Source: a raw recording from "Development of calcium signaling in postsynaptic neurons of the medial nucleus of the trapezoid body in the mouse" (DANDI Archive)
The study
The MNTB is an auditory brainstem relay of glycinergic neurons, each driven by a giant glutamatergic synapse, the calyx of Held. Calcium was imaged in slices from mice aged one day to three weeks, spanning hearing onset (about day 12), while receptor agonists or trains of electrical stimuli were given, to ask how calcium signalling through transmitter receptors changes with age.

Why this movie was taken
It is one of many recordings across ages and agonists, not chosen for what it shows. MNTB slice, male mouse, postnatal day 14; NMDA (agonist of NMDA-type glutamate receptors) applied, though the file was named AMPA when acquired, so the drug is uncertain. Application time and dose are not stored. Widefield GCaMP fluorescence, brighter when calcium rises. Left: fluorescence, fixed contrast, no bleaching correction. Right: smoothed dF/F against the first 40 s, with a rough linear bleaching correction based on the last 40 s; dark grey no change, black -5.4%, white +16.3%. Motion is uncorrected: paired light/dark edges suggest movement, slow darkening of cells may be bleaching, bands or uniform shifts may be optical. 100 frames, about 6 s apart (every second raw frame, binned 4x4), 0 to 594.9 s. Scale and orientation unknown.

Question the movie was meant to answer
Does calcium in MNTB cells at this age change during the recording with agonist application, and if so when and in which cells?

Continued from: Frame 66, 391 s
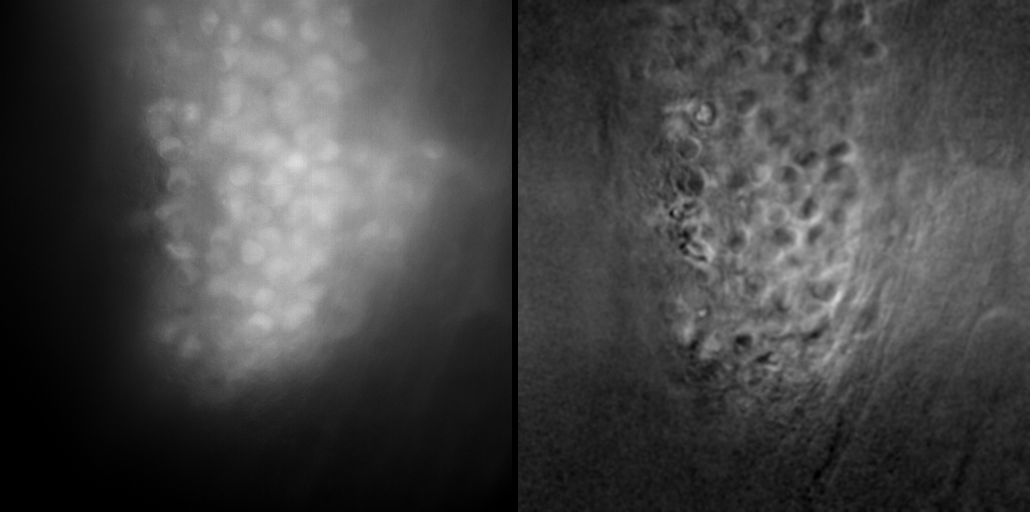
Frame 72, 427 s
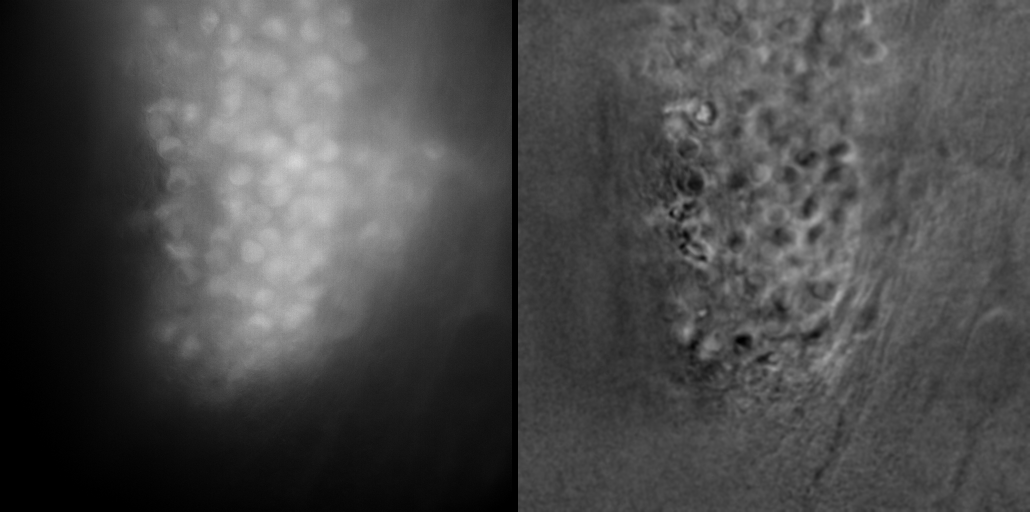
The MNTB is approaching rest but has not fully reached it: no second response appears through 427 s, and the nucleus as a whole retains about a fifth to a third of its peak rise. The second marginal cell keeps dimming: its bright rim largely disappears and its body is now slightly darker than nearby tissue. The pale rims around several mid-nucleus somata also weaken, while their dark centres stay in place. Slow calcium extrusion probably accounts for part of this shared decline, but for single cells bleaching and the lasting focus shift are at least as likely now that none holds a clear whole-body signal.

One mid-nucleus soma shows a faint pale patch at 427 s. The whole cell is not brightening, and its outline has become crisper in the fluorescence, so it is probably coming into focus rather than taking up calcium. The dark bands at 391 and 403 s disappear between frames across tissue and background alike, so they are optical. The continuing quiet suggests that the earlier recruitment was a single response, with drug washout and receptor desensitization both still possible.

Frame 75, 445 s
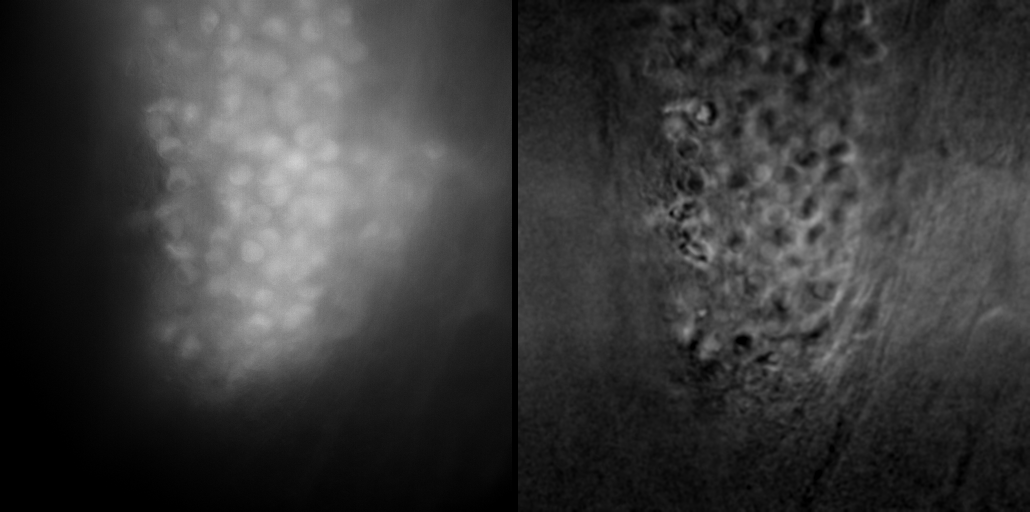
The MNTB neurons settle further toward resting calcium through 445 s, with no new recruitment and no second flare among earlier responders. The mid-nucleus soma with a faint pale patch at 427 s keeps it, slightly clearer, and a nearby soma keeps only a weak pale ring. Neither fills and fades as the recruited cells did. The first soma's own brightness is no longer rising, so a change of focus explains its growing contrast better than residual calcium.

The dark-centred somata and the marginal cells' edges hold their pattern, so the tissue is moving very little and no progressive swelling is evident. The darkening at both ends of the nucleus at 445 s extends into cell-free background, so it is optical rather than a fall in neuronal calcium. What remains of the nucleus-wide rise is close to the uncertainty of the bleaching correction. This fits neurons whose calcium entry and extrusion are nearly balanced again, but it cannot tell whether drug has washed out or receptors remain desensitized.

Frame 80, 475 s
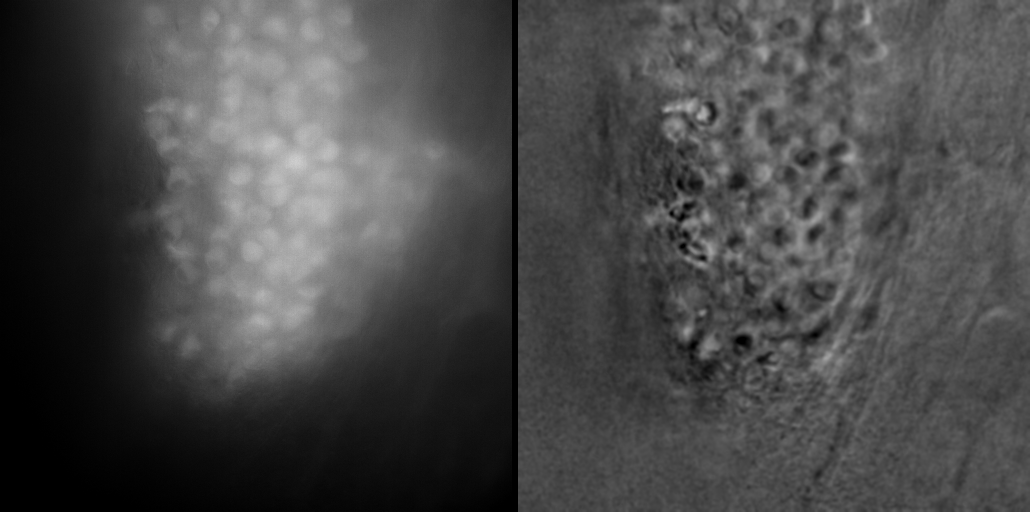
The MNTB neurons stay close to resting calcium through 475 s, with no new recruitment and no second flare. The mid-nucleus soma with the small pale patch still holds it and stands out a little more than at 427 s, while the dark-centred somata and marginal cell edges keep much the same pattern. Residual calcium should have been lowered by extrusion, whereas this patch grows clearer in a cell whose outline is sharpening, so a slow focus shift is the better explanation.

The darkening toward both ends of the nucleus lifts at 451 s, returns at 457 to 463 s and lifts again by 469 s, across cells and empty background together, so it is optical. When it lifts, the haze between somata is within a few per cent of the tissue outside. That fits neuropil and deep cells having largely recovered, but the bleaching correction is drawn toward zero late in the recording, so it cannot prove it. Without a second agonist challenge, this quiet cannot show whether the receptors are available again or still desensitized.

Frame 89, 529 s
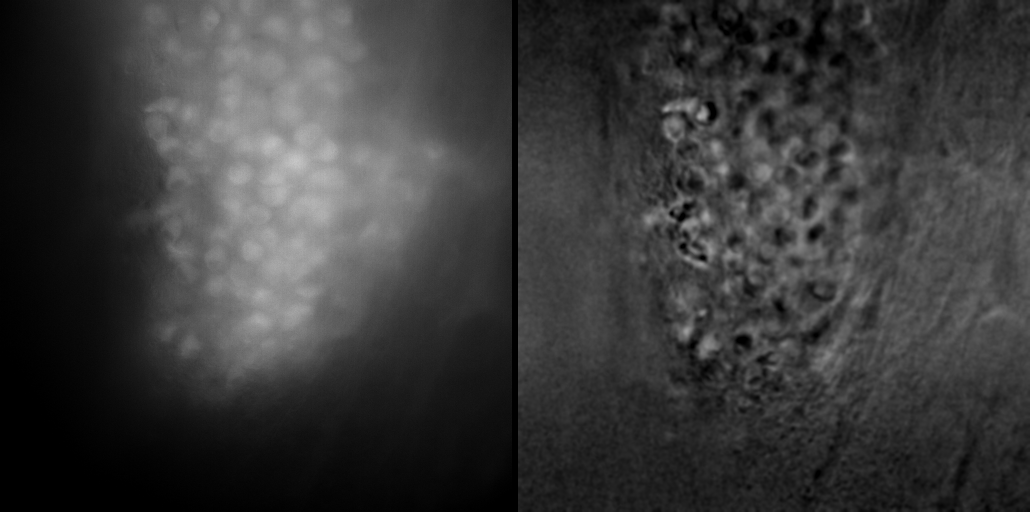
The MNTB neurons remain near resting calcium through 529 s, with no new recruitment and no second flare among the earlier responders. The nucleus brightens by about 1.5% around 487 to 505 s and then dims, but cell-free background beside it does the same, so this is not a second response. The mid-nucleus soma with the pale patch stays clear against its dark-centred neighbours even as its own brightness falls after about 500 s, which again points to focus rather than calcium. The slice also begins to slide sideways again, altering the edges of the marginal cells. The darkening toward both ends of the nucleus at 505 s, gone by 517 s and back at 529 s, crosses cells and empty background alike, so it is optical.

A late level near zero is partly built in by the bleaching correction, but somata now also lie within a few per cent of the level expected from their fading before the response. Together with cells that filled, faded and then stayed quiet, this supports near-complete recovery. Such stability fits entry and extrusion in balance, probably with buffers and pumps holding calcium low, but receptor availability remains untested.

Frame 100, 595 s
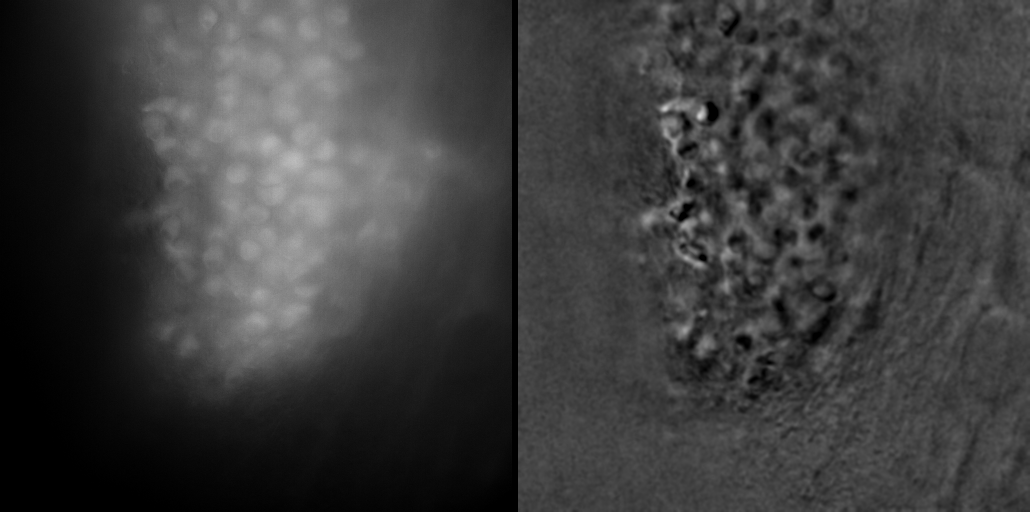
The MNTB neurons end the recording near resting calcium: no soma fills with new signal between 529 and 595 s, and no early responder flares again. The mid-nucleus soma loses part of its small pale patch from about 553 s, while the slice slides by nearly a tenth of a soma diameter and the marginal cells' edges change. Displacement or focus therefore explains the patch better than clearance of residual calcium. The dark-centred somata largely keep their pattern, with no sign of late calcium overload or obvious further swelling.

Overall, calcium began rising at about 156 to 168 s, spread unevenly among neurons until the nucleus-wide peak near 240 s, then declined over minutes, falling to half at roughly 340 to 385 s and close to the expected bleaching level by the end. This slow transient suggests agonist-driven entry, probably amplified by voltage-gated channels, with extrusion gradually winning. Without drug timing, blockers or a second challenge, the movie cannot separate NMDA from AMPA receptors, or washout from desensitization.

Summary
MNTB principal neurons normally receive glutamate from calyces of Held. Bath agonist bypasses the calyx and can raise calcium through receptors and, once the cells depolarize, voltage-gated channels; buffers and pumps then lower it. From 0 to 150 s the neurons showed no calcium rise: somata faded together at about 2% per minute, with only movement edges and optical bands. Calcium began rising at 156 to 168 s, first in tissue beside the nucleus and then in a few somata. It spread unevenly through 174 to 204 s, and individual cell bodies filled abruptly from 204 to 246 s. Early responders flared briefly above their surroundings, then stayed on a plateau while others joined, including the second and third marginal cells. The nucleus-wide signal peaked near 240 s and declined over minutes: about three quarters or more remained at 288 s and half at roughly 340 to 385 s, and it came close to the expected bleaching level by 595 s. No second response followed. Late dark-centred somata probably reflect focus shift, tissue deformation and bleaching rather than calcium below rest.

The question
The movie largely answers this. Calcium changes: essentially every measurable MNTB soma region rises above its pre-response fading line between about 168 and 216 s, typically by about 16% at its peak, although out-of-focus light from neighbours is included in each. The best evidence for single cells is whole-body filling at 204 to 246 s, in tapered-end somata, then mid-nucleus somata and marginal cells; the frame at 246 s contrasts with quiet somata at 150 s. Tapered-end cells tended to rise and peak earlier than those at the opposite end. Agonist is the likely cause: two other slices of the same age recorded with NMDA begin rising at about 160 to 180 s and reach half-maximum within about 12 s of this one, as a shared application schedule would produce. The application time is still not stored, the drug could be NMDA or AMPA, and there is no vehicle control. Movement, haze and bleaching limit single-cell amplitudes and decay times, and one slice cannot show an age effect.

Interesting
1. Neurons were recruited at different times, each flaring above its surroundings and then holding a plateau as neighbours joined (204 to 246 s). They may differ in receptor number, potassium conductance or drug access. I am confident of the staggering, not its cause. Repeated applications with a tracer dye, then with tetrodotoxin or potassium-channel blockers, could test whether the order follows the cell or the drug.

2. Tissue beside the nucleus brightened before most somata (156 to 162 s) and faded slowly from about 174 s; the flanking tissue rose later and levelled off by about 210 s, before the somata peaked. Neuropil, axons or glia could respond separately. Confidence is high for the early signal and low for its source; cell-type-restricted GCaMP with two-photon imaging could identify it.

3. Somata became dark-centred with pale rims after the response, and neighbouring parts of the nucleus shifted by different amounts as the tissue blurred. In another NMDA slice of this age, a steady picture began to deform only when calcium rose, and NMDA enlarges cultured cortical neurons (PMC3758302), so agonist-driven swelling is a real possibility. The clearest soma here widened by less than a tenth, within the blur, so confidence is only moderate to low. Z-stacks with a calcium-insensitive volume marker, with and without agonist, would separate swelling from drift.

